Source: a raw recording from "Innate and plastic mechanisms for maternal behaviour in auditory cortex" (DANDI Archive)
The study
Isolated mouse pups emit ultrasonic distress calls, and virgin females can learn to retrieve pups while co-housed with a mother and litter. The authors imaged excitatory or inhibitory neurons in the auditory cortex of female mice during pure tones, pup calls and tempo-morphed calls, asking how much call sensitivity is innate and how experience and oxytocin shape it.

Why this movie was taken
It is one of many recordings, made to compare sound responses across stages of maternal experience. Mouse NV28 (C57BL/6) is a pup-naive virgin female at baseline, before co-housing. In vivo two-photon imaging shows a calcium indicator (type not recorded) in inhibitory neurons; cells brighten as calcium rises with firing. Pure tones in half-octave steps were played, but sound times are not stored. One grey panel, 232 frames about 0.26 s apart, 0 to 59.14 s, cut from raw frames 772-1005 of 1450. A centred 3-frame running mean (0.8 s) and slight smoothing blur fast changes. Contrast is fixed; motion and bleaching are uncorrected. Scale is not recorded; the picture may be rotated or mirrored. The excerpt was not chosen for its content and may be uneventful.

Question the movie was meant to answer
Does the fluorescence of inhibitory neurons in a naive female change while tones are played, and in which cells?

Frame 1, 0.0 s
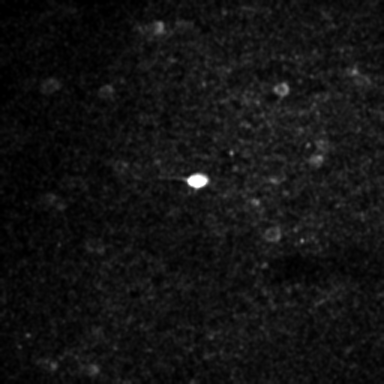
This is a sparse set of inhibitory neurons in the auditory cortex of a living, pup-naive female mouse. Interneurons are a minority of cortical cells, which fits the dozen or so scattered somata here. Thalamic and local excitatory inputs normally drive them when sound arrives; they release GABA onto pyramidal cells and onto each other, shaping how strongly, how long and how selectively the circuit responds. Spikes open voltage-gated calcium channels, and the indicator turns that calcium into fluorescence that rises quickly and decays more slowly. Pure tones test which of these cells respond to simple frequencies before any experience with pups.

Most cells are dim at the start, consistent with low calcium, though one frame cannot separate quiet firing from weak indicator expression. Several show a bright cytoplasmic rim around a dark nucleus, as expected when the indicator stays out of the nucleus. One central neuron is different: its soma is saturated and filled, with a thin neurite leaving one end. It may be firing strongly, or it may be overloaded with indicator or unhealthy; whether it fades will help decide, but clipping could hide changes. The faint background probably includes out-of-focus dendrites and axons, and the dark patch below the ringed cells is probably a blood vessel.

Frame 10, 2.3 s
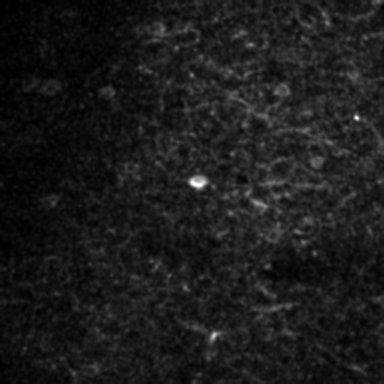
The interneurons' dendrites and axons most likely fill with calcium together, as if a volley of input had reached the local inhibitory network. The upper ringed cell has already dimmed by 0.5 s; the central neuron holds until about 1 s. Then, between 1.5 and 2.3 s, the neuropil nearly doubles in brightness across the field, and long, thin processes and a branched structure below stand out. The haze brightens too, including over the less labelled side, while the dark vessel and the other cell bodies stay where they were, so most of this is added signal rather than a swap of one plane for another. Dendritic calcium rises with synaptic input and local regenerative events, and axonal calcium with spikes (PMC6664352). A tone could supply such input, but sound times are missing.

The central neuron goes the other way, losing well over a third of its signal, and the pair's upper member is lost in the brighter haze. Less firing, perhaps through inhibition, could dim the central soma; a small shift in focus is the rival. Its dimmer middle shows that its earlier filled look was partly clipping.

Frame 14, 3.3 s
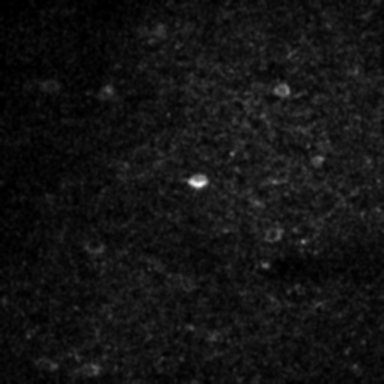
The calcium that filled the interneurons' processes is probably being cleared. The neuropil stays bright to about 2.6 s, has lost half its rise by about 3.1 s and is nearly back to its starting level by 3.3 s, taking with it the branched structure and the small bright spot, perhaps a process seen end-on. A rise over about half a second and a similar fall fit a brief volley of activity reported by an indicator and blurred by the averaging.

The rims around dark nuclei near the vessel and on the far side become clear again, partly because the haze around them has gone. That does not need a return of the tissue from another depth, though a slight movement, for example a startle, could contribute.

The central neuron does not recover with the clearing neuropil: it stays at about half its opening brightness through 3.1 s. Its calcium may still be low, so this soma and the surrounding processes carry different signals. The upper ringed cell is only slightly brighter, too little to claim a response.

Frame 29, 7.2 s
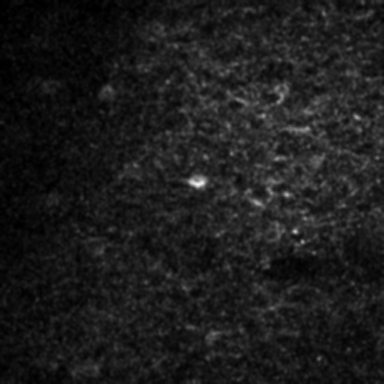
Several interneuron somata gain calcium first, and then a second wave of activity probably sweeps their processes. Between 3.1 and 4.1 s the central neuron nearly doubles, and the upper ringed cell and the pair's lower member more than double, while the surrounding neuropil stays low and steady. Renewed firing explains this better than focus, since the vessel-side cell changes much less. The pair's upper member appears as well and is clearest near 5.1 s, which a small shift could help. These cells largely hold until about 5.4 s and then fade, the central neuron last.

From 6.7 to 7.2 s the neuropil doubles again. A dense mesh of processes appears, with the branched structure below and a hooked process beside the upper ringed cell, while the central neuron dims once more. The two neuropil waves come about five seconds apart and have the same rapid course. A repeated sound could drive them through thalamic and local input; sound-evoked or spontaneous twitching remains a rival, and could also explain some of the somatic dimming.

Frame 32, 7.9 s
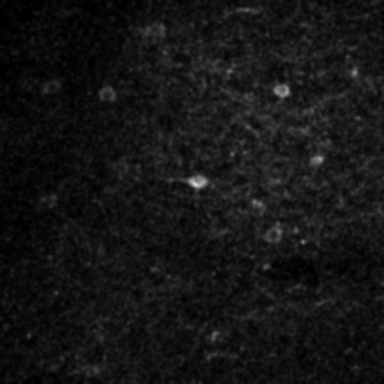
The second wave of calcium drains from the interneurons' processes. The neuropil weakens steadily from 7.2 to 7.9 s, losing more than half its rise, much as it did after the first wave, and the cells by the vessel and on the far side stand out again as the haze clears. The three-frame averaging may make a quicker fall look this gradual.

The hook hangs from the upper ringed cell at 7.4 s, is a stub by 7.7 s and is gone by 7.9 s, leaving a compact ring. It is probably that cell's own proximal dendrite, lit while its calcium was high and then fading; a slight change of focus could also hide it.

The central neuron reaches its lowest brightness near 7.7 s, later than the neuropil peak, even as its neurite becomes easier to see. A true dip in calcium fits this better than loss of focus. The soma to its right, the pair's lower member, has begun to brighten by 7.9 s, probably with renewed firing, though sharper focus may help. No sound time is available to tie either change to a tone.

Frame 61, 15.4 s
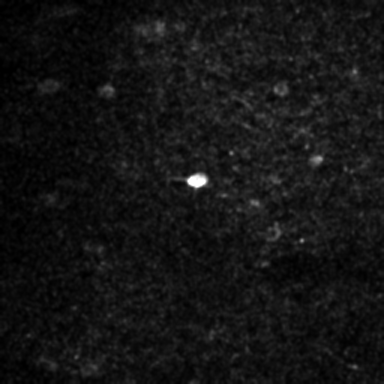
Three interneurons now rise and fall with clearly different timing, and their processes brighten again. The central neuron peaks near 8.7 s, falls by about 40% by 9.7 s, partly recovers, dips at 11.8 s and then reaches its strongest, clipped level at 12.8 s, where it largely stays through 15.4 s. The upper ringed cell is dim at 9.2 to 9.7 s, more than doubles to a peak at 11.3 s, dips, peaks again near 12.5 s and fades to its lowest by 14.3 s. The pair's lower member peaks near 8.7, 11.3 and 13.3 s. Separate bursts of firing and calcium clearance fit these courses, because the cells do not change together as defocus would predict.

The neuropil brightens by about half in two smaller waves, at 11.3 and 12.5 s, when a branched process near the ringed cell also shows. The second falls about five seconds after the last wave, continuing the earlier spacing; the first does not fit it, so spontaneous activity is probably mixed in. This time the central neuron brightens with the neuropil rather than dimming. A small shift may still contribute as the pair's lower member changes shape, and clipping hides the central neuron's peak.

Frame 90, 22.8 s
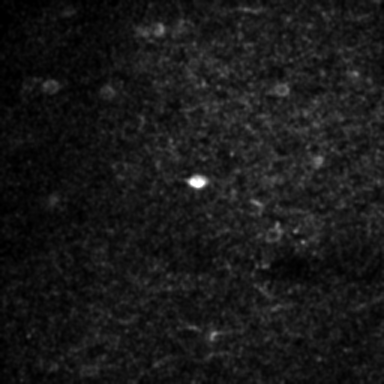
The central neuron's calcium probably falls and rises repeatedly, strengthening the case that it is active. It loses more than half its signal between 15.4 and 17.9 s, until a dark centre shows inside a weak rim, partly rebrightens by 18.9 s, dims again at 20.0 to 20.2 s, and is clipped at 21.5 s with its neurite traceable farther than before. The upper ringed cell, the cell by the vessel and the neuropil change far less between 17.9 and 21.5 s, so refocusing explains these swings poorly. Separate bursts of firing could produce them, with calcium cleared in between. The uppermost far-side soma also brightens, about threefold from 19.5 to 22.0 s, so more than one cell may have been driven.

The dark centre fits a nucleus that excludes indicator, which, with the fading, makes the overloaded or unhealthy reading less likely.

At 22.5 to 22.8 s the neuropil rises by about half and the branched structure below lights up, two of the earlier five-second intervals after the wave at 12.5 s. Calcium is probably rising in the interneurons' processes again. The central soma dims and its neurite weakens as this happens, as in the first two waves, but a small movement cannot be excluded.

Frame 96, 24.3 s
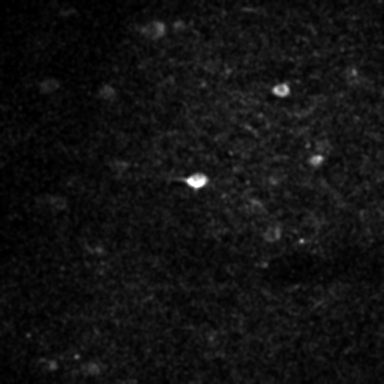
The upper ringed cell probably fires as the wave of calcium in the interneurons' processes subsides. Its rim more than doubles from 22.8 to about 24.1 s around a nucleus that stays dark, while the neuropil falls back to its resting level and the branched structure fades. The cell by the vessel stays almost constant, so a general return to focus would not explain so large a rise. The pair's lower member also brightens over the same time, by roughly half, but it becomes more compact, so focus may contribute there.

Two far-side somata fade instead, and the central neuron dips to show a dim patch in its middle at 23.3 to 23.6 s before clipping again by 24.1 s. This mixture of rises and falls suggests that neurons within the inhibitory network follow different inputs. The processes may carry early synaptic drive and axonal spikes from many cells, including some outside the plane, while individual somata fire later; that is a guess.

The five-second spacing of the neuropil waves makes a regular sound a reasonable candidate for the trigger, but no tone can be named without its timing.

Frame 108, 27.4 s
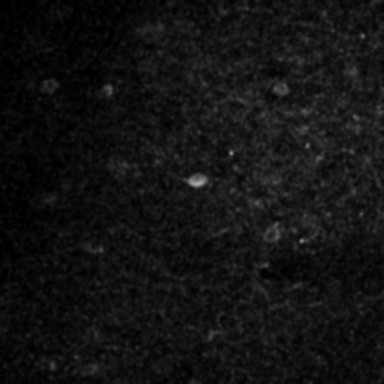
Calcium probably falls in several interneurons together. From 24.3 to 25.6 s the central neuron drops from clipped to a rim around a dark centre, and the upper ringed cell and the soma to its lower right dim too. The ringed cell loses more than half its signal by 26.6 s with its rim and nucleus still clear, as expected if firing slowed and calcium was pumped out. The cell by the vessel stays almost level and the neuropil remains low, so neither broad defocus nor general bleaching explains the loss. Shared input ending, from a tone or a change in arousal, could explain the timing.

The central neuron rebrightens slightly near 26.1 to 26.4 s and then falls further by 27.1 s, before the neuropil brightens. The right-hand soma is nearly gone by then as well. These late falls are therefore not simply the result of the next wave, although some local focus change may add to the loss of the right-hand soma. At 27.4 s the neuropil and the branched structure are just beginning to brighten, so calcium is probably starting to rise again in the interneurons' processes.

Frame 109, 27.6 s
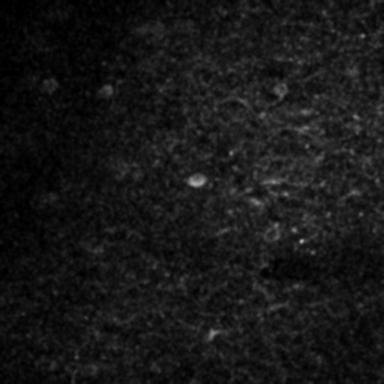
The interneurons' processes probably take up calcium abruptly. Within one frame the neuropil brightens by more than a third, short, thin dendrites or axons stand out between the central neuron and the far right, and the branched structure below strengthens. The hook reappears joined to the upper ringed cell, which strengthens the reading of it as that cell's own proximal dendrite, now lit.

The somata take little part. The ringed cell's rim hardly changes once the brighter surroundings are allowed for, the cell by the vessel weakens only slightly and keeps its dark nucleus, and the central neuron, already dim, falls a little further. Dendritic input, and spikes in axons of cells outside the plane, could brighten processes before or without these cell bodies. A small movement could favour the same structures, but it would not readily brighten the haze over the whole field.

This wave begins about five seconds after the last, as the earlier ones would predict. A regular stimulus fits that, though the tone record needed to prove it is absent.

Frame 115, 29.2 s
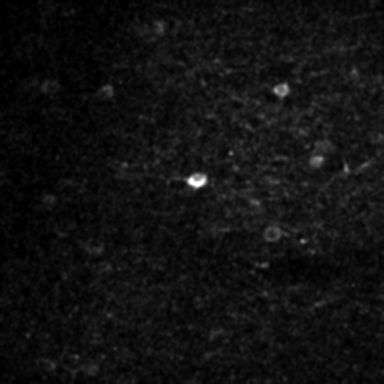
The wave of calcium in the interneurons' processes peaks and clears, and several somata then brighten. The neuropil and branched structure are strongest at about 27.9 to 28.2 s and are mostly down by 28.7 s. The hook, brightest near the peak, is nearly gone by then. Between 27.6 and 28.7 s the upper ringed cell and the pair's lower member more than double, and the central neuron rises from a dim rim to clipping by 29.2 s. Their dark nuclei and positions persist. Firing that follows the early volley in the processes could produce this order, which resembles the rises after the earlier waves.

A forked process beyond the pair appears at 28.2 s, stands out until 28.9 s and fades by 29.2 s. Because it lags the general neuropil, it may be one dendrite with its own later calcium event; a dendrite briefly passing through focus is also possible.

At the peak, processes curve around a dark, soma-sized gap beside the central neuron, possibly an unlabelled cell body or a small vessel.

Slight refocusing may help the somatic rise, since the pair's upper member and the central neurite also become clearer.

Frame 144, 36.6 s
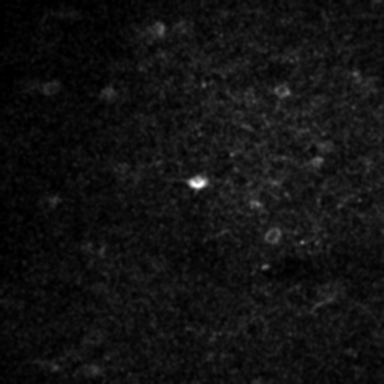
The upper ringed cell and the lower member of the close pair probably share two rises in calcium. Both peak by 30.2 to 30.5 s, fade by 31.7 to 32.8 s, brighten less by 33.8 to 34.0 s and are dim again by 35.8 s. The neuropil stays low throughout, and at 31.7 s the ringed cell is dim yet keeps a crisp rim around its nucleus, as expected if firing slowed and calcium was cleared. Shared excitatory drive, from tones or from a change in arousal, could make two interneurons rise together.

The pair's upper member follows a different course, clearing near 31.2 and again near 34.8 s, about a second after its partner peaks, and the vessel-side cell's rim breaks up at 32.8 and 35.3 s. Slight refocusing may contribute, or the upper member may fire later.

The central neuron runs almost opposite to the pair. It is bright at 31.7 to 32.3 s, loses about 40% by 33.3 s, just as the other two begin their second rise, regains clipping by 34.8 s and dims again by 36.4 s. Opposite swings in cells within one plane suggest different inputs, perhaps inhibition of one by others, though that is a guess.

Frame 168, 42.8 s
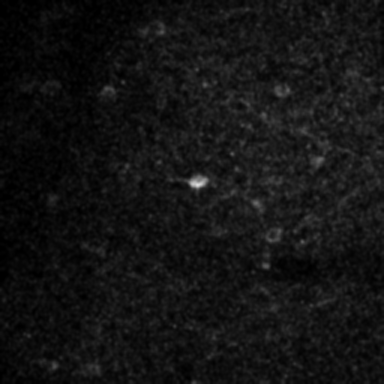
The clearest sign so far of separate calcium rises in individual interneurons comes here, because the cells peak in sequence. By 37.6 s the upper ringed cell brightens sharply and the central neuron clips again, losing its dim upper patch. The ringed cell peaks near 38.4 s and fades by 39.7 s. The upper member of the close pair reaches its own peak near 38.9 s, its clearest so far, and the lower member near 39.2 to 39.4 s; the lower cell then dims by 40.4 s. A burst of firing followed by calcium clearance fits each rise and fall. The stagger, half a second to one second, could reflect different inputs or tone preferences, and it weakens the shared-drive reading of the last note.

Slight refocusing still contributes, since the vessel-side cell's rim weakens at 38.4 to 39.7 s and then recovers. The neuropil rises only slightly near 37.4 s, so these somatic rises are not spilled light from a bright surround. The central neuron dims from about 39 s and more clearly after 40.4 s, probably with falling calcium. By 42.8 s faint processes emerge, so the neuropil is probably beginning another wave. No response can be tied to a tone.

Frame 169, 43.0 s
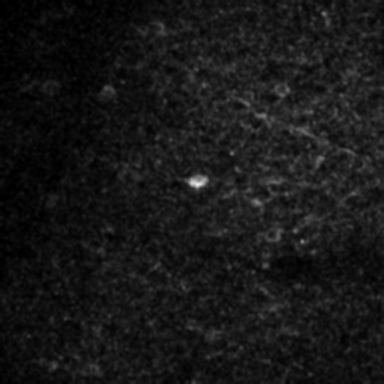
A wave of calcium probably enters the interneurons' processes again. Within one frame the neuropil brightens by about a quarter, and a long, thin dendrite or axon lights up as a broken line beneath the upper ringed cell, extending toward the far right. Parts of it were already faintly visible at 42.8 s, so it was in the plane before it brightened. Its aligned segments suggest one process weaving through the plane, though several could overlap, and its parent soma cannot be identified.

The ringed cell's rim, the soma to its lower right and the vessel-side cell look weaker mainly because their surroundings are brighter; none loses much signal of its own. The central neuron also changes little. Activity confined at first to dendrites and axons fits this, with input arriving before, or without, strong firing of these cell bodies.

The wave falls about three of the five-second intervals after the one near 28 s, again matching the earlier rhythm. Movement could still alter which processes are sharpest, but on its own it explains the field-wide brightening poorly.

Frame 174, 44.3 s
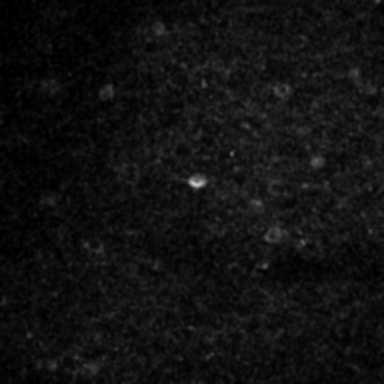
Calcium leaves the interneurons' processes while the central neuron keeps losing it. The neuropil peaks near 43.3 s and is back at rest by 44.3 s. The long process and the ringed cell's short proximal dendrite persist to about 43.5 s; the dendrite is gone by 43.8 s, and the long process breaks up and vanishes by 44.3 s. Clearance of calcium accounts for this, and the far-side cells and the soma to the ringed cell's lower right become easier to see as the haze fades. That soma also changes from a narrow streak to a compact body, so a little refocusing probably contributes.

The central neuron is more informative. After the waves near 2.6 and 28 s it soon brightened to clipping, but here it dims through 43.5 s and further by 44.3 s, to a bright crescent along its lower edge around a probable nucleus. Its calcium is therefore probably lower now, extending the decline that began near 39 s. No cell shows a clear rise that could suggest a tone response.

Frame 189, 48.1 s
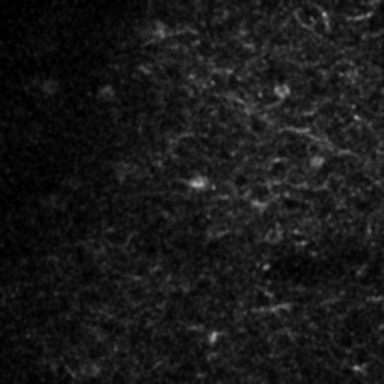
The central neuron and the upper ringed cell probably both gain calcium before another wave sweeps the neuropil. The ringed cell brightens first, more than doubling between 44.3 and 46.1 s, then loses about a third by 46.6 s and partly recovers by 47.6 s. The central neuron climbs more slowly, from a crescent around its probable nucleus to about twice that brightness, just reaching clipping, by 47.6 s. The neuropil stays low over these seconds and the vessel-side cell weakens slightly, so broad refocusing explains the rises poorly. Renewed firing, driven by tones or ongoing activity, fits both. Slight refocusing may still help the pair's upper member, which appears from 45.6 s.

Faint processes emerge at 47.6 s, and by 48.1 s the neuropil is about half as bright again, with a dense mesh and the branched structure back. Calcium has probably entered the interneurons' processes once more, one five-second interval after the wave near 43.3 s. The hook rejoins the ringed cell, again fitting its proximal dendrite, and the rim stays fairly bright.

The central neuron dims sharply as the mesh appears, as it did near 2.6 and 7.2 s. Suppression of its firing is possible, but so rapid a fall suggests that a small movement, perhaps a twitch, also contributes.

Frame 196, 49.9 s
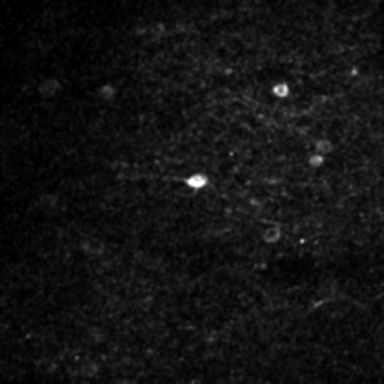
The interneurons' processes lose their calcium, and the upper ringed cell and central neuron then brighten strongly. The neuropil is brightest at 48.4 to 48.6 s; the mesh and branched structure collapse by 49.2 s and the hook leaves the ringed cell. A thin, forked process below that cell shows briefly at 49.4 s, perhaps one dendrite whose calcium outlasts the rest.

The ringed cell fades to a dim rim by 49.2 s. From then to 49.9 s it more than doubles to a very bright ring, and the central neuron climbs about threefold to clipping, while the vessel-side cell, already a rim around a dark nucleus, changes much less. Firing after the neuropil wave is the likely reading, as after the waves near 2.6 and 28 s. Refocusing remains a rival for part of it, since the neurite lengthens and the pair's upper member emerges over the same frames.

If the waves mark sounds, these somatic rises would come about a second later than the activity in the processes, but the sound times needed to show that are not available.

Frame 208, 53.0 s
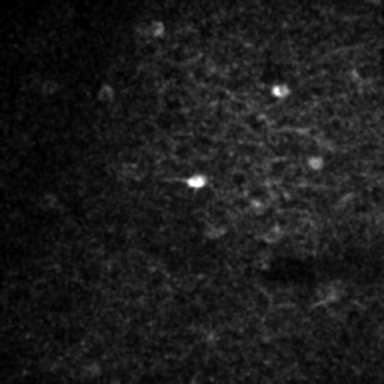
The upper ringed cell probably loses and then regains calcium before another wave reaches the processes. Its rim dims by about a third from 49.9 to 50.9 s while staying a clear ring around the nucleus, then doubles to a peak near 52.0 s. The vessel-side cell's rim changes little to 51.5 s, so refocusing explains this swing poorly; slowed, then renewed firing fits better. The lower member of the close pair also brightens by 52.0 s, though it changes from a cap to a round body, so focus probably contributes. The uppermost far-side soma brightens in parallel. The central neuron stays clipped, hiding any matching dip.

At 52.5 to 52.7 s the central neuron's upper part dims and the pair's upper member weakens. By 53.0 s the neuropil has risen by well over half, processes spread around the dark, soma-sized gap seen near 28 s, and the ringed cell has passed its peak. Calcium is probably filling the interneurons' processes again, one interval of about five seconds after the last wave. The pair's upper member is hard to see against this brighter haze, so its disappearance says little about its firing; slight movement may also blur the vessel-side rim.

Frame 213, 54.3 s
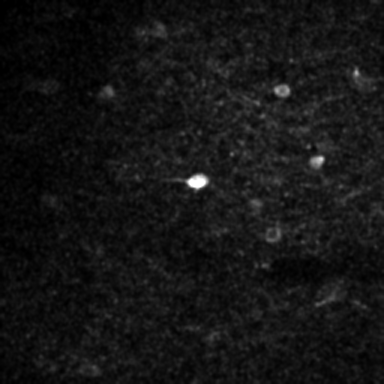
The wave in the interneurons' processes reaches its strongest level and drains away. The neuropil peaks near 53.2 s, about twice its resting brightness, and has lost most of the rise by 54.3 s. Parallel processes stand out between the upper ringed cell and the central neuron at the peak and then fade. The cell by the vessel is clearest around its dark nucleus from 53.8 s. Calcium clearance in the processes explains the fading; the left and lower parts of the field dim together with the mesh.

The somata diverge. The central neuron rises moderately to clipping as its neurite lengthens, and the pair's lower member brightens by about two thirds between 53.8 and 54.3 s, probably with new firing. The ringed cell instead keeps an even rim but is dimmer than at 53.0 s, so its calcium has probably fallen since the peak near 52.0 s. Opposite changes in cells so close together argue against focus as the main cause, although small shifts may add to each.

The branched structure is only weakly lit in this wave, though the neuropil is at its brightest. Different waves may recruit different processes, as different inputs would.

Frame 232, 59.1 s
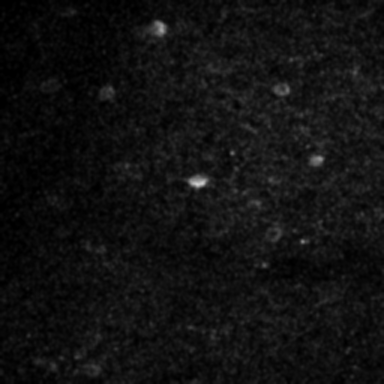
Several interneurons end the movie with falling calcium, though not steadily, while one far-side cell goes the other way. The central neuron holds near clipping to about 56 s, loses a third by 56.8 s, partly recovers near 57.9 s, and by 59.1 s is a bright crescent along its lower edge, probably around its nucleus. The soma to the upper ringed cell's lower right peaks at 54.5 to 54.8 s and halves by 56.3 s. The ringed cell rises slightly to 56.3 s, then fades mainly after 57.6 s while keeping its rim and nucleus clear. Slowed firing with calcium being cleared fits this; bleaching alone would not, since these cells recovered after earlier dips. The neuropil shows only a small rise near 56.3 s.

The uppermost far-side soma more than doubles between 55.8 and 58.4 s and stays bright. It probably fired, but it also sharpens, and the central neurite shortens, so a small depth shift may contribute.

Overall, fluorescence in this naive female's interneurons does change, in single somata and, most regularly, in their neuropil, whose larger waves fall at or near multiples of about five seconds. That regularity makes a link to the stimulus protocol likely, but no response can be matched to a particular tone.

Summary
Inhibitory interneurons in auditory cortex normally receive thalamic and local excitation and release GABA, controlling how strongly, how long and how selectively the circuit responds. Their spikes admit calcium, which the indicator reports.

Two kinds of activity shape this movie. First, the interneurons' dendrites and axons brighten together in waves lasting about a second, most clearly near 2.6, 7.2, 12.5, 22.5, 28, 43.3, 48.4 and 53.2 s. The larger waves raise the neuropil about 1.7 to 2.1-fold over the whole field while cell bodies and the vessel keep their places, so calcium is the likelier main cause than a change of depth. Second, individual somata gain and clear calcium on their own schedules. The central neuron falls and recovers repeatedly, for instance between 15.4 and 21.5 s and from 39 to 47.6 s. The upper ringed cell peaks near 11.3, 24.1, 30.2, 38.4 and 52.0 s, and the lower cell of the close pair near 13.3, 30.2, 39.3 and 54.6 s. One far-side soma ends brighter. Repeated recoveries argue against bleaching alone. Small movements probably add to some changes.

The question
The movie answers in part: yes, fluorescence changes while tones are played. The neuropil gives the strongest evidence of a link to the protocol. Its brightness repeats on a cycle of about 5.1 s, exactly 20 raw frames. The same cycle appears, with nearly the same position in the frame count, in four other pure-tone recordings, five recordings from four mice in all, and was not clear in a pup-call recording from this mouse. A tone presented once per cycle is the natural reading, though the stimulus log is needed to confirm it.

Among cell bodies, changes are most convincing in the central neuron (15.4 to 21.5 s and 44.3 to 47.6 s) and the upper ringed cell (22.8 to 26 s, 37 to 39.7 s and 49.2 to 52.0 s). The pair's lower cell is a weaker candidate. The vessel-side cell changes much less, so it is a useful, though imperfect, control. Among the frames above, the central neuron's bright soma at 15.4 s and crescent at 44.3 s show the contrast. The ringed cell's changes are not locked to the cycle here, so they may be spontaneous or depend on which tone is played. Clipping hides response size, and apparently unchanging cells cannot be called unresponsive.

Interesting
1. The neuropil follows the 5.1 s cycle, but not equally: the wave is large on some cycles and nearly absent on others, such as 17.7, 33 and 38 s. Input tuned to certain frequencies could explain this. Confidence is high for the rhythm and moderate for a calcium response to tones. Pure tones can also trigger whisking and body twitches in mice (PMC13326863), and event images differ somewhat from resting ones, so tone-locked movement may contribute. Test with stimulus timestamps, face video and a calcium-insensitive reference marker.

2. The central neuron dims around the neuropil wave on most cycles, including some with hardly any wave (17.9 and 33.3 s), but brightens at 12.8 and 38 s. It may be inhibited by other interneurons when most tones play. Confidence is low to moderate, because only 11 cycles were seen, the pattern was noticed afterward, and movement could dim it. Test with repeated, randomised tones and cell-attached recording.

3. The ringed cell and the two cells of the pair peaked in sequence near 38.4, 38.9 and 39.3 s. They may receive different inputs or prefer different tones. Confidence is low to moderate, from one sequence with some focus change. Test with volumetric imaging over many repeats of each tone.

